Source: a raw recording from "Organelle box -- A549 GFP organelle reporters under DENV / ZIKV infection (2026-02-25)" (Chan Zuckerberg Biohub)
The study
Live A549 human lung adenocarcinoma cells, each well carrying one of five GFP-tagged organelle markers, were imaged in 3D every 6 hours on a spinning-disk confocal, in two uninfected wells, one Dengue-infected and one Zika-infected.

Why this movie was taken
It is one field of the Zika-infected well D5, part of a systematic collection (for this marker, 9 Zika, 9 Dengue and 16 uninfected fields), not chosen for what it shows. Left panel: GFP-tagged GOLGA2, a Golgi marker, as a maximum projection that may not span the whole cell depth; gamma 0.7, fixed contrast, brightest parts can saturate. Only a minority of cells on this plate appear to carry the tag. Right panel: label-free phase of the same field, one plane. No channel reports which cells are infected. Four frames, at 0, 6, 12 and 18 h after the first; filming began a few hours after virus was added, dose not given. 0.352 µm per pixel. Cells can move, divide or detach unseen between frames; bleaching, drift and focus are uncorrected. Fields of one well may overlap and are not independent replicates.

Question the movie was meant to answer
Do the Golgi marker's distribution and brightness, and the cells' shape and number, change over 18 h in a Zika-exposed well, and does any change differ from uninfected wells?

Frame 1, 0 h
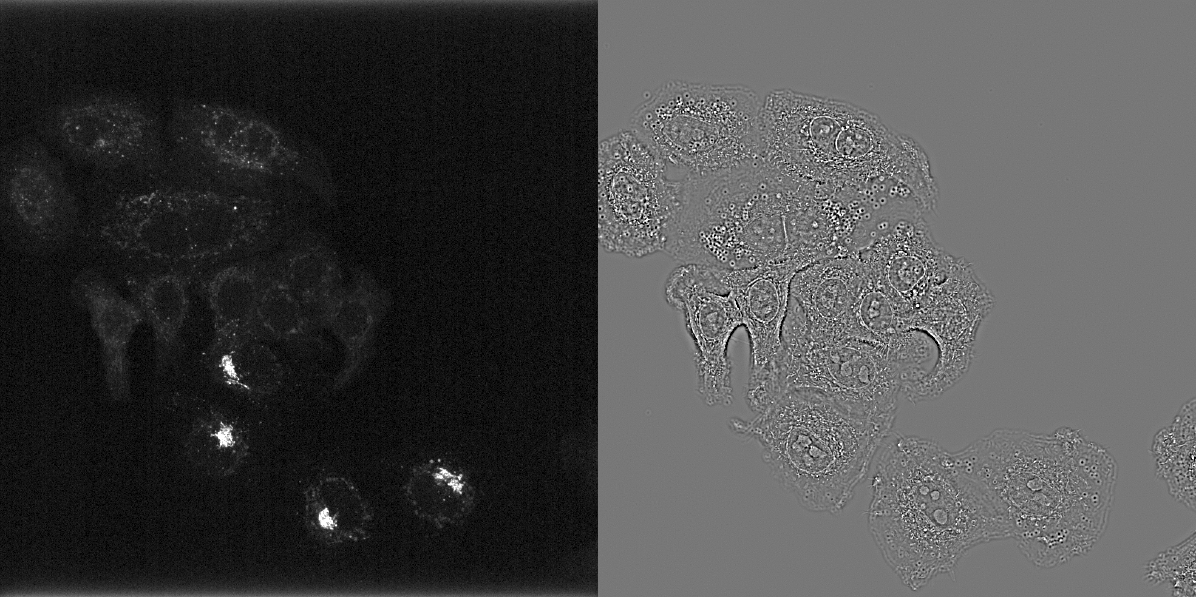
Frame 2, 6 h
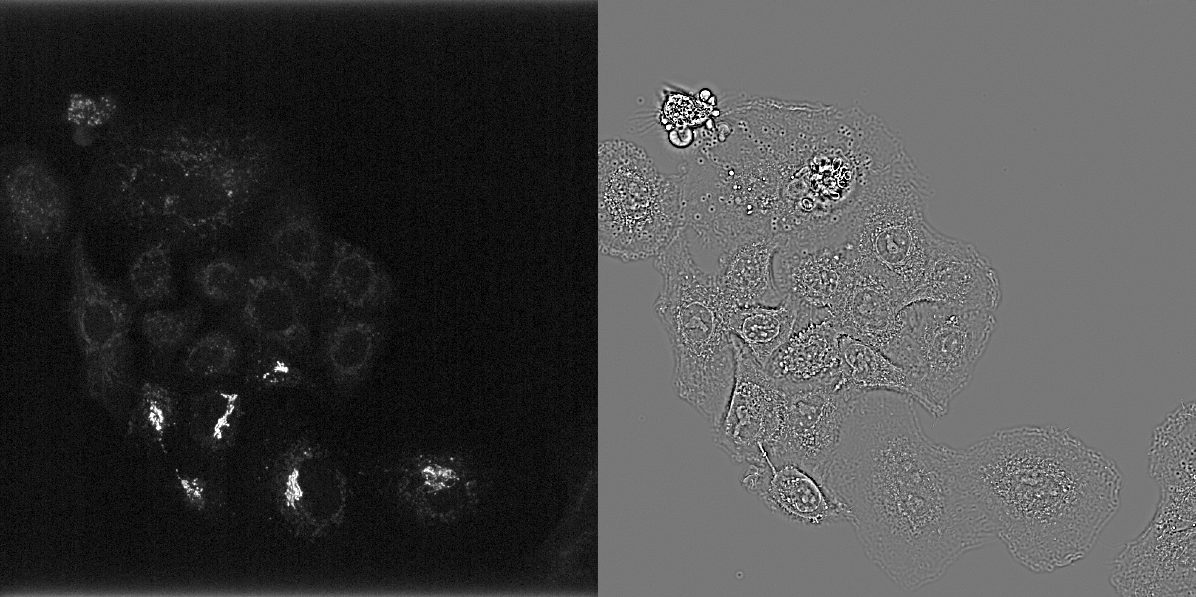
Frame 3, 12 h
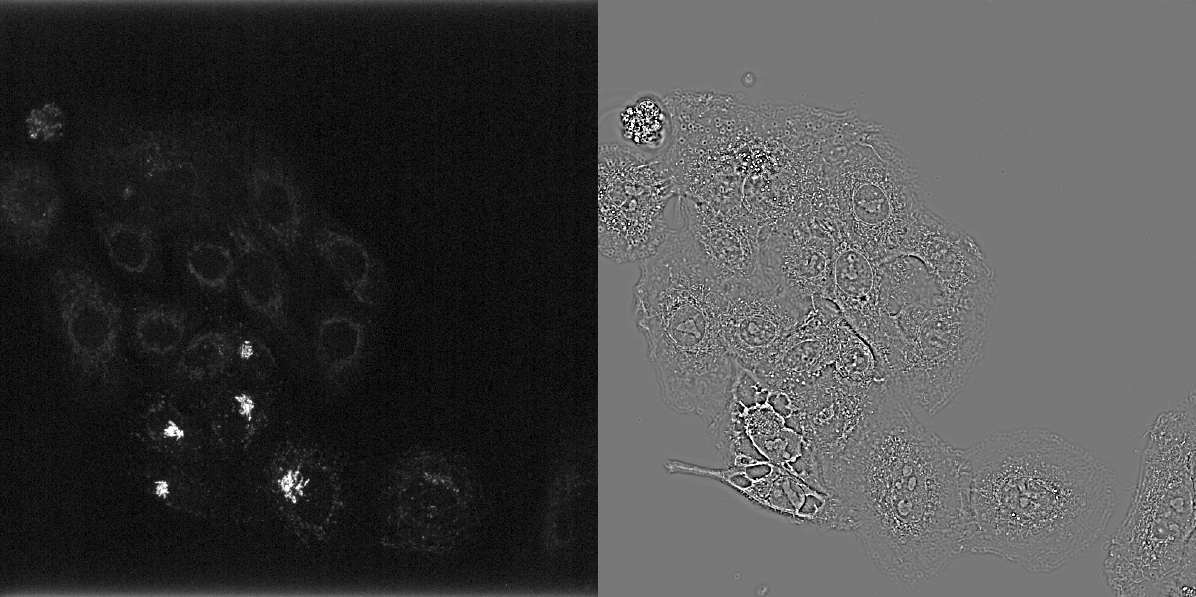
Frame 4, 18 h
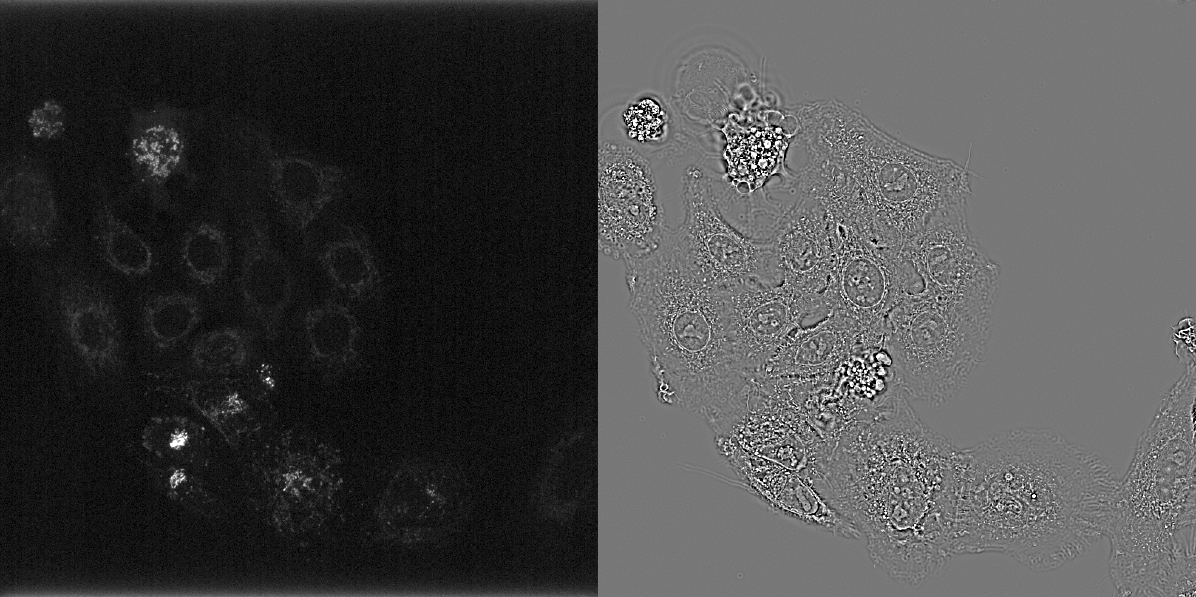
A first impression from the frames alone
Golgi-localised GOLGA2 signal nearly disappears in a cell that still looks alive. Seen: the bright Golgi of 6 h is reduced to weak grains by 12 h and does not recover by 18 h, although the cell stays flat with a visible nucleus. Neighbours stay bright at 12 h, which argues against uniform bleaching. Inference: scattering alone should leave many visible puncta or a raised cytoplasmic haze, and neither is obvious. The tagged protein may therefore have been degraded, cleaved or released as diffuse signal below detection. A Golgi outside the projected depth remains possible. In other work GM130 loss accompanies Golgi disassembly, but nothing here shows the cause.

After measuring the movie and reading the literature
One cell's Golgi marker scatters, then nearly vanishes
In one field of lung cells from a Zika-exposed well, one flat, attached cell lost nearly all of its bright compact Golgi marker within six hours and one touching neighbour lost most of its own six hours later; whether either cell was infected, and whether the protein was destroyed or only spread too thin to see, could not be tested.

What could not be tested comes first: whether this cell was infected, whether death signalling had begun, and how much protein the full stack holds.

A compact Golgi ribbon usually sits beside the nucleus and breaks up in division, stress or death (established knowledge). In this Zika-exposed field, one flat tagged cell has such a ribbon at 0 h and a looser one at 6 h. By 12 h it has a short chain of grains and faint specks, and it does not recover. Compact signal falls from 42.7k to 1.2k; the whole-cell sum falls from 78k to 41k, then 27k, a level untagged cells also reach. The cell stays spread and attached, though its nuclear detail is irregular at 18 h.

One touching neighbour brightens to 12 h, then falls from 67k to 14k and scatters. The count is therefore one near-total and one partial case, 2 of 15 object-steps in this field. A shared sequence is inferred from four frames.

Was protein lost? Scatter is visible, and dim signal rises as the ribbon breaks up, which speaks for redistribution; it then falls by 18 h, which speaks for loss. The number of specks did not rise. A maximum projection could have produced much of the fall by itself: simulated conserved haze loses 40-80% of its projected sum, while bright specks lose none. A Golgi outside the projected slices is unlikely but not excluded. I put true loss at 45%.

Was it Zika? There were no repeats in five other movies. A well-tagged field of the same well keeps its bright Golgis, and two more have no interior bright objects. In two uninfected fields the screen also flags 6 of 29 object-steps. By eye these fit migrating or dividing cells, including one mitotic cell whose Golgi returns, but one edge case stays unresolved. So no excess over control is shown. Some cells in this field are dying, and early death is a live rival.

The kind of event is known. The nearest paper, PMC8648732, shows Zika and dengue scattering GM130 in fixed cells at 48 h. Golgi stress makes proteasomes destroy GM130 (PMC6972958), and coxsackievirus and HSV-1 lower it. The record has no paper. What is left as new is the live order of events in one cell of unknown infection state. Raw-stack sums, viral antigen, active caspase-3 and a second Golgi marker would decide.

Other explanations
1. Conserved protein, diffuse below the noise floor of a maximum projection: about 40%. For: simulation; dim signal rises at 12 h. Against: dim signal falls again by 18 h. Not excluded.
2. Golgi outside the projected slices or out of focus: about 7%. Against: flat cell, sharp grains where the ribbon was, two successive frames, neighbour bright at 12 h. The full stack is needed to exclude it.
3. Bleaching, drift, display scaling: about 1%. Against: neighbour rises 90k to 103k meanwhile; ZIKV_4 Golgis stay bright. Against my reading: the untagged colony's median also falls, 9.8 to 7.9 over 18 h, far too little.
4. Mitosis: about 3%. It CAN make this fall: an uninfected cell went 46k to 10k, but rounded and recovered by the next frame. The target is flat at every frame and does not recover. A division between frames is not strictly excluded.
5. Early apoptosis with caspase cleavage: about 25%, overlaps with the main explanation. For: dying neighbours, irregular nucleus at 18 h. Against: still flat 6 h after loss is first seen. No caspase readout.
6. Silencing or turnover of the tag: about 10%. Against: ribbon shape breaks up too.

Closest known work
Nearest: PMC8648732 (passages opened). DENV and ZIKV in Vero, BHK-21 and C6/36 turn compact GM130 into a fuzzy cytoplasmic pattern; NS1 alone does so in Vero and BHK-21. Same: Zika, GM130, dispersal. Differs: fixed at 48 h, other cell lines, infection shown by NS1 stain. Left as new here: only a live order of events, loosening, scatter, fading, in one tagged A549 cell whose infection is unknown.
PMC6972958 (passages opened): Golgi stress causes proteasomal degradation of GM130, required for dispersal; drugs or knockdown, no virus.
PMC4551966 (passages opened): Coxsackievirus B3 takes GM130 to undetectable by 18 h with ribbon disruption in HeLa; population measurements, picornavirus.
PMC6992570 (passages opened): HSV-1 lowers GM130 with Golgi fragmentation, partly caspase-dependent; other virus and cell.
PMC8435300 (passages opened): Golgi barely visible by electron microscopy in Zika-infected glioblastoma cells; fixed.
PMC13392929 (word search): no passage on GM130 cleavage by flavivirus protease found.
PMC11627363 (not opened, abstract): H5 influenza swells and fragments the Golgi in A549.

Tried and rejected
Rejected as full explanations: bleaching, drift, scaling, saturation. Rejected: conservation of all signal in bright puncta inside the projection (simulation). The simulation assumes slice number, thickness and noise that the record does not give.
Automatic screen: it catches the visible case, but also flags migrating and dividing cells in uninfected fields (6 of 29 object-steps at 70 px), so its raw rate does NOT show an excess in the Zika field (2 of 15); only inspection by eye separates them.
Dropped: the claim that uninfected Golgis never fall (one fell in mitosis, one edge case is unresolved). Dropped as evidence: two further tagged cells beside the blebbing cell that weaken at 18 h (17.5k to 5.5k and 36.9k to 8.8k); identity is by position only, one may be dying, and the screen does not flag them. Untagged-cell levels rise in hand-placed circles (13k to 36k) while the colony median falls, so they are only a rough range. The ZIKV_4 hand tracks are approximate; z4_left at 0 h is an uncertain match. One ZIKV_4 cell fades gradually, 88k to 26k.

